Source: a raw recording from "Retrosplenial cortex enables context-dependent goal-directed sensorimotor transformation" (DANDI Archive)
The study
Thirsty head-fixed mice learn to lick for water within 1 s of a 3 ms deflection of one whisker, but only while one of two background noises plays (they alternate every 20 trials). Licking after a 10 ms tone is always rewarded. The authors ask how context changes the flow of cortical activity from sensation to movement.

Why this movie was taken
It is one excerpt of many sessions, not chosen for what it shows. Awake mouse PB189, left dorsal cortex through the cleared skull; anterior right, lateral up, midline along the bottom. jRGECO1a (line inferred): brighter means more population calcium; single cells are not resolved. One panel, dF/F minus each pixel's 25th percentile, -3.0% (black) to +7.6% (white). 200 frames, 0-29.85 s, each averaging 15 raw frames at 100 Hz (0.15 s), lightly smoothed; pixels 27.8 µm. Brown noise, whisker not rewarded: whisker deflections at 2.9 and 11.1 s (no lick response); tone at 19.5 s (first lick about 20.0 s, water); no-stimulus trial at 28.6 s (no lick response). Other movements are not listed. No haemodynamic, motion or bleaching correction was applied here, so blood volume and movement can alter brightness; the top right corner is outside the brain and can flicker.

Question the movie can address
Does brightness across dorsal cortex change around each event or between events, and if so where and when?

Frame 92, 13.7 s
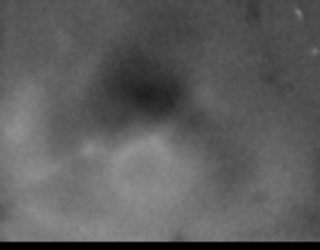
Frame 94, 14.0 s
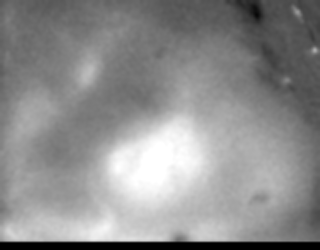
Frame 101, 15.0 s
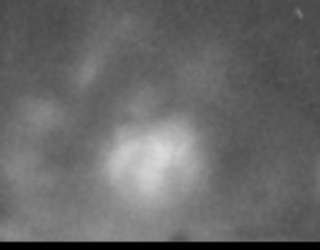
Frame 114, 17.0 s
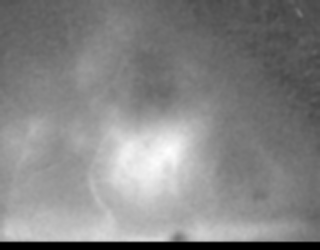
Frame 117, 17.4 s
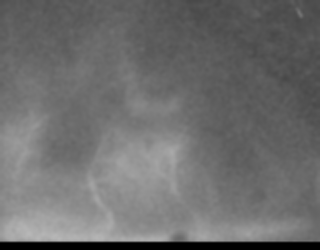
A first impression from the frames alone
The unprompted 14 s bout shares a composite signature with the lick bout and may be an unlisted lick or jaw movement. Seen: at 14.0-14.4 s and at 19.6-20.4 s the same elements occur together. These are frontal rise, midline rise, core burst, dark spots at the frontal border, and a small anterolateral focus (weak at 14.4 s, clear at 20.4 s). The 16.2-17.0 s bout keeps the core but shows mainly a fine ripple at the border and less frontal rise. Inference: 14 s and 20 s may share a movement, such as licking or jaw opening, while 16-17 s is a different body movement. Background only rules out lick responses in trials and says other movements are not listed. If true, the bout is not a movement-free control for the tone. Shared tissue shift could create part of the match.

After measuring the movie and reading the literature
Unprompted 14 s burst resembles the tone burst
In one film of one mouse, an uncued burst at 14 s shared its brain-wide brightening and a shift at the edge of the brain with the burst after a rewarded tone at 20 s, so the mouse probably made a similar movement, but whether that movement was a lick could not be tested.

The movement itself was not tested: no lick sensor or face video is available here, and no raw image allows true motion correction. A substitute, removing everything that follows the border signal, abolished the match between the bursts (r -0.74). Because that signal nearly labels the two bursts, it would also remove real shared activity, so the result is inconclusive, but it does not help the claim.

What is seen is one pair of bursts in one film of one mouse. Just outside frontal cortex, the same fixed dark and bright spots appear in both: their maps correlate at 0.98, against 0.25 for the burst at 16-17 s. In the whole film the pattern occurs exactly twice, at 13.65-15.15 s and 19.65-21.75 s. The cortical maps also match beyond what the 16-17 s burst explains (0.71), which 0 of 46 other windows equal. Frontal cortex rises 3.9% and 2.9%, against 1.4% at 16-17 s; core and midline do not discriminate. The small anterolateral focus, called weak, is the film's strongest at 14.1 s.

Contrary measurements matter. The 20 s burst still resembles the 16 s burst once the 14 s map is removed (0.59). Only the 14 s burst follows deep frontal dimming. Border amplitude tracks frontal brightness (0.75), so part of the frontal excess may be displacement. In the tdTomato mouse, midline and medial frontal signals rise by 5.6% and 2.6% without calcium, although ALM and tongue/jaw cortex do not.

Was it a lick? In this mouse's three films the border pattern occurs in 1 of 1 lick trials, 1 of 10 trials without a lick response, and once uncued. The exception was a tone, so the pattern also fits 2 of 2 tones. It starts before the recorded lick in the main film. In a second mouse a border jump with frontal and midline rise occurred just before a trial, in the enforced lick-free period. Neither non-lick case had a simultaneous full core burst, whereas 3 of 3 lick trials of the second mouse had one with the border shift. A lick is therefore possible (about 35%), as are jaw movement without contact and a startle or posture change. Task rules allowed licking at 14 s.

In the passages read, the source paper analyses stimulus-aligned and pre-stimulus periods and not such bouts. The nearest paper opened, PMC8285666, already shows that jaw movement broadens cortical signals and that midline and frontal signals are partly intrinsic. What remains is a modest case: at 14 s this mouse was probably moving much as it did after the tone, so that moment should not serve as a quiet control.

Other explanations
(1) Unlisted spout lick at 14 s, about 35%. For: border pattern in 1 of 1 PB189 lick trials and only 1 of 10 trials without a lick response. Border plus frontal rise with core at least 5.5% also accompanies 3 of 3 PB185 lick trials. Licking was permitted at 14 s, since only the final 2-5 s before the 19.5 s tone had to be lick-free. Against: the border pattern in the same mouse with a tone and no lick response (0.65); border onset at 19.65 s precedes the lick at about 20.0 s; PB185 border maps in lick periods are inconsistent (r -0.35 to 0.97).

(2) Jaw or tongue movement without spout contact, about 25%. For: fits the tone without lick and the pre-lick onset. Against: nothing direct.

(3) Startle, neck or posture movement, licking being added at 20 s, about 20%. For: pattern in 2 of 2 PB189 tone trials, starting within 0.3 s; in PB185 a border jump, frontal and midline rise and focus at 18.15-18.6 s, inside the lick-free window. Against: no cue at 14 s; none in 3 of 3 trials of 16214121.
Limit on the non-lick cases used against (1): neither has a simultaneous full core burst (core 3.4% in the laser session, rising to 7.7% only after the border reset; 2.3% in PB185).

(4) Different movements that displace the border alike, about 15%. For: A has preceding frontal dimming and no auditory/whisker start; B-C given A is 0.59.

(5) Displacement and blood volume alone make the match, about 5% as sole cause, some contribution likely. For: border covaries with ALM (0.75); regression removes the match; the tdTomato mouse shows midline +5.6% and medial frontal +2.6% at 14.1 s. Against: in that mouse ALM stays near 0 and tongue/jaw M1 near -0.6% until 14.4 s, both below -1.4% at 15 s; the core outlasts the border shift.

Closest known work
Nearest: PMC8285666 (opened, passages), same lab, widefield licking task. Preparatory jaw/tongue movements, localisation to ALM when only quiet trials are kept, and smaller positive midline and frontal signals in tdTomato mice. Same: movement broadens the signal and part of it is not calcium. Differs: trial averages. Left as new: only that one unprompted bout matches a cued one in both border shift and cortical map.
PMC9671502 (opened, passages): widefield signals around self-initiated lever pulls, paw movements and licks. Differs: decoding, no matching of an uncued to a cued bout.
PMC7332290 (opened, passages): spontaneous, movement-triggered and lick-task GCaMP imaging.
PMC10255067 (not opened): ALM units in spontaneous licking and forelimb movement.
PMC13313688 (source, opened in passages).

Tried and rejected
Raw whole-cortex correlation: all three pairs are at least 0.86. Midline and core: equal in bout B. Anterolateral focus as a lick marker: exceeds 1.1 repeatedly in the no-lick session 16214121 and reaches 1.49 at 18.45 s in PB185 before the tone. Border regression: abolished the match (r -0.74) but its regressor nearly labels the two bouts, so it cannot separate motion from activity. Lick rhythm: not resolvable at 0.15 s. PB185 border contrast drifts, so absolute values are unreliable.
Preparation: dF/F scaling and subtracting a static 25th percentile cannot create transients or move spots in time. Averaging 15 frames hides lick rhythm and fast jitter and blurs onsets to 0.15 s. Clipping at white affects at most 4% of pixels in A and C. The excerpt gives one pair only, so frequency is unknown. Projection of depth in widefield imaging means cortex and overlying tissue shift cannot be separated.

